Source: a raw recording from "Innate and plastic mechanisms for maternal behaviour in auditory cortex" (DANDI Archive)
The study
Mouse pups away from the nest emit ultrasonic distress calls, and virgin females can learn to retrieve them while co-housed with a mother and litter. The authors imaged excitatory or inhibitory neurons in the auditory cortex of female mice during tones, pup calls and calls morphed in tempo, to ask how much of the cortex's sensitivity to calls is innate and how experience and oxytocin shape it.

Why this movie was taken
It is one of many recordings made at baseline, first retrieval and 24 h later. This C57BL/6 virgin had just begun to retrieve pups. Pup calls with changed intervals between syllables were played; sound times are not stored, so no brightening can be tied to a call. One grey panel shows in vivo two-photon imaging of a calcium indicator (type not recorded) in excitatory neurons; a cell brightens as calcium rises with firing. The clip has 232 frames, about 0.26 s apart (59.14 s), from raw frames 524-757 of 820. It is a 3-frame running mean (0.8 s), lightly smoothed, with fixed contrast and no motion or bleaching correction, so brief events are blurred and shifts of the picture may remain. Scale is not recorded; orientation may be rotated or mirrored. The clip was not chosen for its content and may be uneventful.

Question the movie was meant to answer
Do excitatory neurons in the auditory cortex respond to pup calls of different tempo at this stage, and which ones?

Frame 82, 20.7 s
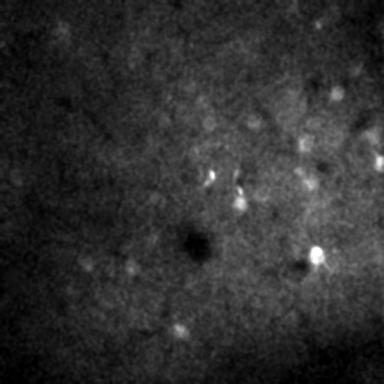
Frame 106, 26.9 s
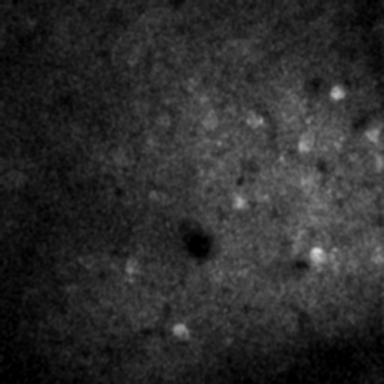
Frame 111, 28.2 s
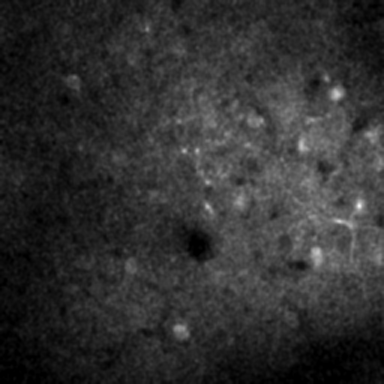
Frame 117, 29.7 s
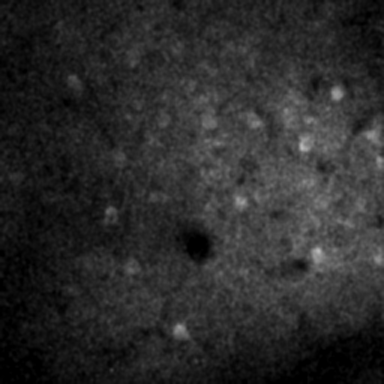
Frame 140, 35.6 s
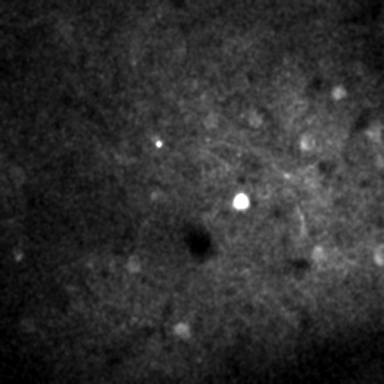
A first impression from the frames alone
A recurring pinpoint calcium signal lies on the branched neuron's trunk while that neuron is otherwise quiet. Frames: the point that stands out at 25.3 s is faintly present at 21.8, 23.6 and 26.9 s and again at 37.1 s, in the same place. At 15.9 and 54.0-54.5 s the branched neuron's trunk runs through or within about a resolution width of this place. The point lights without the trunk or centre. Knowledge: a single spine can take up calcium through NMDA receptors without a somatic spike. Inference: this may be a repeatedly used synaptic input or dendritic hot spot on an identified neuron, seen between its own bursts. The notes treated it as an unrelated single event.

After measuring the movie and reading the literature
Recurring calcium speck overlaps a dendrite, owner unknown
A tiny spot that flashed three times in one minute in mouse auditory cortex overlaps one neuron's branch in the picture, but the recordings cannot show that it belongs to that neuron, and a passing fibre of another neuron is somewhat more likely.

What would settle ownership of this speck, a z-stack or zoomed image, cannot be had from these files. The observation holds; the claim that it is an input on the branched neuron is undecided.

Seen: one point flashes three times in 59 s (22.0, 25.3 and 37.1 s; z 6.8, 13.9, 5.3), with a shoulder at 23.6 s, at one place to about a pixel. The 26.9 s signal is decay. The trunk beside it is flat in all three flashes (z -1.0 to 0.1). The soma is flat in two; at 22 s it is decaying from a small event. The point lies 1.4 px from the trunk's skeleton. One of 32 compact puncta does so, against 0.08 expected, but this overlap was picked after it was noticed.

Two tests bear on ownership, and both are mixed. Spikes travelling back should load shaft and spines (PMC6664352). In burst 3 the trunk brightens on both sides of the site (33-52 and 23-24 units) but only 5-12 at it. That gap appears in 1 of 3 bursts: in burst 1 the site brightens with the trunk (30-31), and in burst 2 it matches its neighbours (15 against 15-20). The unfiltered change in burst 3 is about +14, not zero. Second, rec_15980962 shows the same field (r = 0.82). A cell at the same position is strongly active (z 7-8) while the trunk ROIs stay at most 0.8, yet a point flashes at 12, 13 and 57 s. This suggests a different depth. But the point is 1.6-2 px lower there, one of three flashes coincides with the cell's activity, a short stub beside the cell is visible around 13 s, and that the cell is the same is inferred.

Recurring puncta are common in the four movies counted: 15 of 32, 16 of 44, 16 of 38 and 27 of 50 have repeated events, and 8 of 32 main puncta reappear in the sister recording against 0.46 by chance.

Processing: single-plane imaging could itself produce the overlap, since structures at different depths superpose. The 3-frame mean blurs timing and joins close events; smoothing and 1.5-fold enlargement set much of the 5 px width; background filtering near a bright trunk can depress the point's burst values; gamma makes units non-linear. None would create a fixed point that flashes. The excerpt holds 232 of 820 frames, so its full recurrence is unknown.

I favour another neuron's fine process (about 60%), with a spine of this neuron at about 30%. Cause and link to calls are untested. The nearest opened paper, PMC5928246, already shows single-spine events in auditory cortex with the owner known. Little is left as new.

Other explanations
(a) Spine or hot spot of this neuron, as proposed: about 30%. For: overlap in plane; flashes with no trunk signal (3 of 3 in the main movie); brightens with the trunk in 1 of 3 bursts, perhaps 2. Against: gap in burst 3; visible in the sister recording where the trunk is not. A spine pointing out of plane, failed invasion, or a dimmer or tilted trunk segment would rescue it. (b) Two different structures in the two recordings: possible given the 1.6-2 px offset, about 9%; then the depth argument falls, and ownership is open. (c) Noise, motion or frame artefact: under 1%; z up to 13.9, fixed place, many frames. (d) Focus shift as cause of the flash: unlikely, trunk ROIs did not change with it.

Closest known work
PMC5928246 (opened, passages), nearest: two-photon calcium imaging of dendrites and single spines in auditory cortex of behaving mice, with spontaneous and sound-evoked single-spine events beside shaft events. Same: area, isolated small events. Different: one electroporated neuron, zoomed and fast, so the owner is known. What is left as new here: only that such a punctum recurs in a field-wide recording of a co-housed virgin, with owner unknown. PMC6664352 (opened, passages): review; boutons follow afferent spikes, spine calcium is local under synaptic input, back-propagating spikes invade shaft and spines. PMC11239177 (opened, passages): local synaptic calcium sites in developing visual cortex with spikes blocked. PMC8387235 (opened, passages): co-housed virgins, auditory cortex photometry, no subcellular imaging. PMC6821494 (not opened, abstract opening): spine-resolved imaging in motor cortex. PMC6335263 (not opened, abstract): thalamocortical bouton calcium in vivo.

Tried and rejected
A faint tail up-right of the point at 22 and 37 s suggested a crossing neurite; z only 1.5 and 0.5 and no line in the seed correlation, so not claimed. Distant co-active pixels (r about 0.7 over 80 frames) had no chance control; not used. Comparing brightness between movies was dropped: each has its own contrast scale and gamma. A check failed on a library argument and a check gave no output; both rerun. Not testable: link to calls (no sound times), all 820 frames, z-stack. My first version rated the reader's reading 'not supported' at 70% for a crossing process; the 2 of 3 bursts without a clear gap and the offset in the sister recording lowered this.

